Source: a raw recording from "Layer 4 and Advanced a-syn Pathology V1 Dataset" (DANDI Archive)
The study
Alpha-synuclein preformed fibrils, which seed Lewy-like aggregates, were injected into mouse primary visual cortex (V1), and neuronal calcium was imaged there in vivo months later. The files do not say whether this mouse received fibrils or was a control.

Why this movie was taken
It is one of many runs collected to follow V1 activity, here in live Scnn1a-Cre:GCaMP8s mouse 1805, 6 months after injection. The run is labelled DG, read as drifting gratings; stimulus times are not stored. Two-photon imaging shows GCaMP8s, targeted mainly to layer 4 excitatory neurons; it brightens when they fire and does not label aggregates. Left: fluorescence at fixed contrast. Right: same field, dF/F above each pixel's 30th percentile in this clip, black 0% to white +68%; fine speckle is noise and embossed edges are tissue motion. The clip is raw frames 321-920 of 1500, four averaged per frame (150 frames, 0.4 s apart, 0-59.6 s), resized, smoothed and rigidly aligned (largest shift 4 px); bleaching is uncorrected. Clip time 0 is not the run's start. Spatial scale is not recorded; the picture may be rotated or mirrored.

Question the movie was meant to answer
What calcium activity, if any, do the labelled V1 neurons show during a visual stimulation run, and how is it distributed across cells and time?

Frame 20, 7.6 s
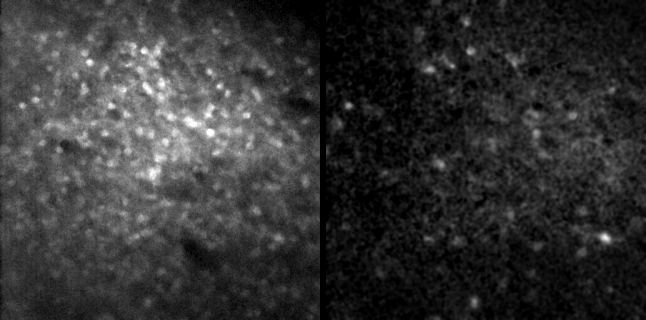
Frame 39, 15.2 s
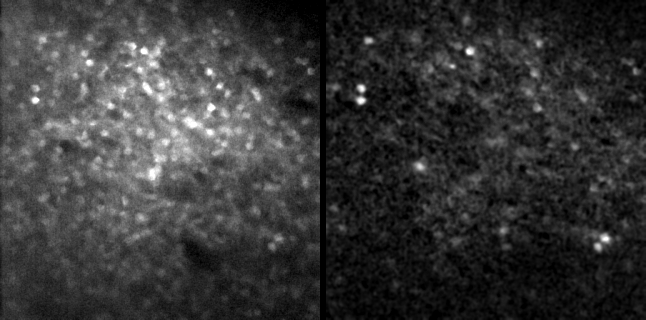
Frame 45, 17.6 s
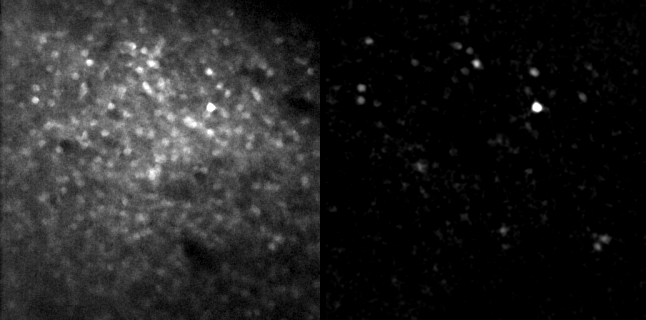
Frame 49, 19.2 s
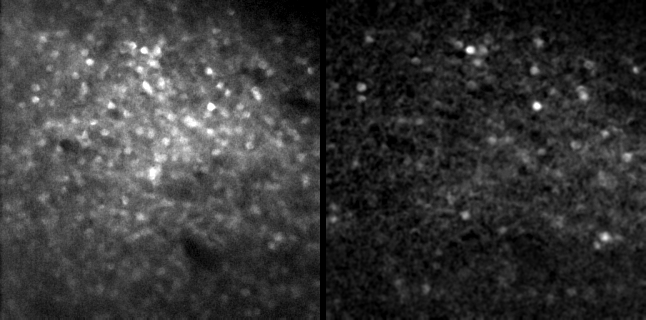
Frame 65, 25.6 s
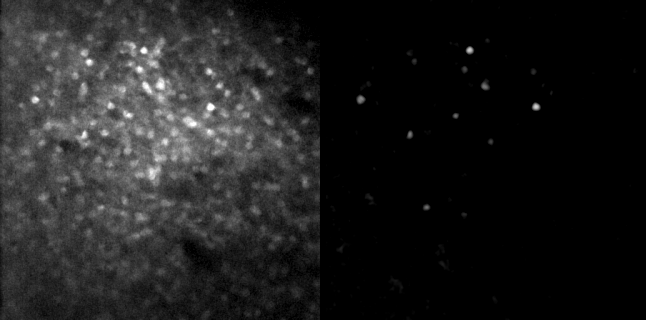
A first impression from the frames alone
Early responders seem to come back about 48-53 s later, with some also returning about halfway, as if the active set runs a slow loop. Frames: by eye, spots at the same positions light in the first 8 s and again in the last 10 s. The isolated outer cell is not evident in the middle sheets, while the other two also light near 25-32 s. The notes describe gradual turnover of the active set but not a return of the same cells. Inference: an ordered sequence of about twelve 4 s directions would take 48 s. Direction-selective cells would then respond once per round, and orientation-selective cells twice, about 24 s apart. Drifting brain state or chance could also bring a few cells back, and the observed intervals are not exact. If real, the recurrence could recover tuning from a run with no stimulus log.

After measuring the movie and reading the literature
A few cells light twice; no loop shown
Four of 15 early-active nerve cells in a mouse's visual cortex lit up again about 50 seconds later, but chance alone predicts three, and the active cells as a group did not come back in a fixed cycle.

The proposed loop is not shown, and the test that would decide it cannot be run here: it needs the full 150 s recording and the stimulus order, and the clip holds only two pairs of trials 48 s apart.

Layer 4 neurons of visual cortex receive thalamic drive and many prefer particular grating orientations or directions. Gratings repeated in fixed order should re-light each tuned cell once per round. The first reader saw three cells light early and late in the minute and suggested a 48 s loop.

The individual returns are real. The isolated cell fires at 2.4-8.4 and 49.6-57.2 s, silent between; the margin cell at 2.4-8.8 and 51.6-58.4 s; the edge cell at 2.4-8.8, 30.0-40.8 and from 54.8 s. Averaging four frames, alignment and the 60 s excerpt did not create them: traces come from the fluorescence panel, the same soma shapes recur, residual shift is at most 0.5 px, and bleaching is negligible. The excerpt does limit what lags can be seen, and the early and late windows largely force intervals near 50 s. The margin cell's claimed firing at 25-32 s is absent; a neighbour fired then.

As a population, 4 of 15 early cells return, where chance predicts 3 (p=0.33), and no late window exceeds chance. Sets of newly active cells show no peak at 24 or 48 s (p=0.62, 0.46), whatever the response measure or trial phase. Sensitivity is uncertain: synthetic 48 s loops were found 30, 23 and 1 times of 30 at reliability 1, 0.6 and 0.3; an easier version with copied responses was always found. A weak loop survives.

Some results favour recurrence. Three cell intervals of 46-50 s exceed the one expected, uncorrected. Another run of this mouse has a 44 s onset peak, weaker in plain dF/F, and a 4-month run repeats consecutive trials 16 s apart. These lags disagree with each other and with 48 s, and the spontaneous run of another mouse has its own 24 s peak. Neighbouring trials look alike after deconvolution, but so they do in that spontaneous run, so order is untested.

What is firm is a 4 s rhythm in when cells switch on, strong in 3 of 3 runs of this mouse. It is most simply the stimulus cadence; that is inferred.

The likely account is ordinary: selective, variable neurons under gratings, with a few re-driven cells picked out by eye. Grating responses in layer 4 are established (PMC7092962), and randomised order is one common design. No source paper was found, and nothing biologically new is left.

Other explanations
1. Ordered 48 s direction loop (12 x 4 s), as proposed. FOR: A at 47.2 s; 3 intervals of 46-50 s against 1 (uncorrected); neighbouring 4 s trials are alike when responses are deconvolved (+0.22 to +0.29), as stepping through adjacent directions would give. AGAINST: that neighbour likeness also appears in the spontaneous run (+0.39 to +0.42), so sustained activity or residual calcium explains it; no population peak at 24 or 48 s; 11 of 15 early cells do not return. A reliable loop is unlikely; a weak one is untested. About 0.1.

2. Another period in mouse 1805 (40-44 s, half 16-22 s). FOR: 44 s in 16239331; consecutive matched trials in 16239316 (8/24, 12/28, 16/32 s; r 0.28-0.34 against a top-pair null of 0.11). AGAINST: lags chosen after looking; 16 s is not half of 40-44 s; main clip -0.15 at 40 s and -0.04 at 44 s; in 16239316 44 s has p=0.26 and frame similarity itself varies at 4 s. About 0.07.

3. Slow brain state. FOR: the spontaneous run also regains overlapping sets near 24-36 s. AGAINST: in the main clip the return is of single cells, not of the field. About 0.06 alone; may add to the best explanation.

4. Motion, focus or processing artefact. AGAINST: soma-shaped patches match, residual shift at most 0.5 px, no 4 s power in shift. About 0.02.

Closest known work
Nearest: PMC7092962 (passages opened): two-photon imaging of mouse V1 to layer 4 with drifting gratings; nearly all layer 4 cells respond, orientation selectivity about 0.32. Same: area, layer, stimulus class. Differs: 16 directions, 6.5 s stimulus with 13 s blank, usually at least 8 repeats, no fibrils.
PMC9329297 (passages opened): 12 directions x 6-7 spatial frequencies, randomised, 1.5 s + 1.5 s, 10 Hz. Same: typical design. Differs: no fixed return lag, other question.
PMC7018721 (passages opened): sparse, trial-variable V1 responses. Differs: natural images.
PMC8643497 (passages opened): fibril-seeded mice, awake two-photon. Differs: striatal injection, S1 layer 2/3, spontaneous and whisking activity.
Left as new: nothing biological; only that this unlogged recording has a measurable 4 s rhythm.

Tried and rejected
My own earlier argument that neighbouring trials are not alike, and so not in direction order, is withdrawn: it depended on counting only rises at one trial phase. Shifted phases give p=0.01, and deconvolved or plain signals give strong likeness, though also in the spontaneous run, so the test decides nothing.
Smoothed full-trace similarity rises to +0.09 at 52 s in the main clip but stays inside both nulls (p=0.23, 0.13). The shifted null is too narrow where activity is bursty.
Matching fields between runs: they do not register (best correlation 0.12).
The lower-border cell (106,315) was first missed; measured later it fires once, 46.8-57.6 s, so it does not return.
One registration attempt crashed in a check and was replaced in a check. Part of the a check printout was cut off; its power test was rerun in a check.

